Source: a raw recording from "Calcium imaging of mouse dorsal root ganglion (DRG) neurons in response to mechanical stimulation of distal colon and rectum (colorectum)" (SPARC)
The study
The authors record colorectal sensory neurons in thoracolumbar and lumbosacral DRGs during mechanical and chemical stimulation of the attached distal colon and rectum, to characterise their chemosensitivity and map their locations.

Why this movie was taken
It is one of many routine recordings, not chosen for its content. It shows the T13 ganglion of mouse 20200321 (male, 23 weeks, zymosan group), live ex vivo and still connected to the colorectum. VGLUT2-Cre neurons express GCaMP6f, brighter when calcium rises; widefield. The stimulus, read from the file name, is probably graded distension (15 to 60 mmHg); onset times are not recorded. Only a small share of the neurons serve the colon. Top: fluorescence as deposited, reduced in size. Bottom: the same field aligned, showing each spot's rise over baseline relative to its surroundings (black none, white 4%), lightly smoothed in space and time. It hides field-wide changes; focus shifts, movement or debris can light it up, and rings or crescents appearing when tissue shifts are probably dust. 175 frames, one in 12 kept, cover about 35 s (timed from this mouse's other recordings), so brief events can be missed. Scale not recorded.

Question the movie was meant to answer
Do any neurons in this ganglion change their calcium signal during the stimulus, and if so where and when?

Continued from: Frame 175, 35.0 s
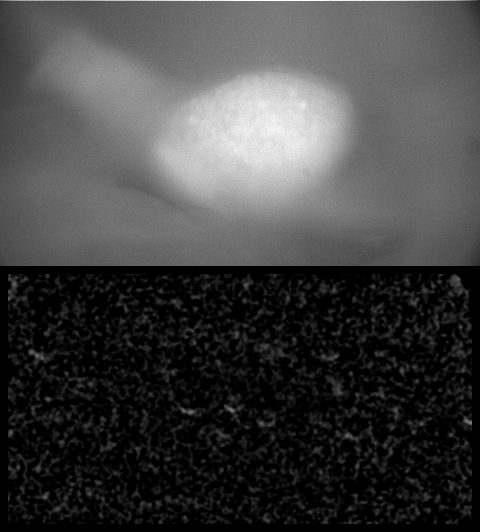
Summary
Pseudounipolar sensory neurons of the T13 ganglion carry signals from peripheral tissue, here possibly the colon, toward the spinal cord. Spikes that invade a soma open voltage-gated calcium channels, and GCaMP6f reports the calcium until pumps and buffers clear it. Most somata showed no detectable change. At least five were active. A small soma beside a bright resting cell fired near 2.6 s. Two neighbouring, slightly deep somata fired at 6.6 to 10.9 s, peaking near 7.6 and 8.0 s; the stronger had also fired near 3.8 s. A soma near the middle gave small rises near 3.8 and 6.0 s, climbed from about 11.5 s to a plateau near 4%, and declined from about 26.3 s. A deep soma near the margin away from the trunk rose at about 14, 21 and 33.5 s. A sharp trunk-side point flickered repeatedly, probably with calcium in a small cell or process, since its total light rose without nearby sharpening.

The ganglion was displaced four times, at about 6.2 to 10.6, 12.3 to 17.2, 18.8 to 23.8 and 25.2 to 30.4 s, by roughly 1, 2, 3 and 5% of its length. These shifts probably mark the four pressure steps.

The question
Yes, several neurons change their calcium signal, but the movie does not show that distension drives them. Onsets were not recorded, yet the four growing shifts match this laboratory's four 5 s steps (PMC6513768). The same ganglion's other distension recording shows the same four shifts, and its two shear recordings do not. Against that clock, no neuron follows the steps. Several fire before the first shift. The middle neuron climbs between the first two, stays high through both later rests, and declines during the largest. The pair is silent in the three larger steps. The marginal soma starts late in two shifts and again after all four. In the other distension recording, the pair's positions are active before the first shift; in one shear recording, the trunk-side point, the stronger of the pair and the marginal soma are active without distension. Spontaneous firing is therefore the likeliest cause. Brief, deep or weak responders may have been missed.

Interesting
1. The tissue shift may serve as a stimulus record. In this mouse's other distension recording, two different somata begin rising within about a second of the third shift, so some step-linked firing may exist in another plane. Confidence in the shift timing is high, in its cause moderate: a T12 distension recording from a saline mouse shows no such shift. Logging pressure and imaging together would test this.

2. Many neurons appear to fire spontaneously. Elsewhere, inflammation raises spontaneous calcium transients in ganglion neurons, and silencing the nerve with lidocaine stops them (PMC11017743). Zymosan could act similarly, but being cut free for ex vivo recording could too. Comparing long unstimulated recordings from saline and zymosan mice, with the nerve blocked, would separate these.

3. The neighbouring pair rises together here, and both positions are active early in the other distension recording. They could share input or be coupled through satellite glia, whose gap-junction coupling increases after colonic inflammation in mice (PMC4602093). Confidence is low, because the stronger cell also fires alone. Faster, confocal imaging with a gap-junction blocker would test this.

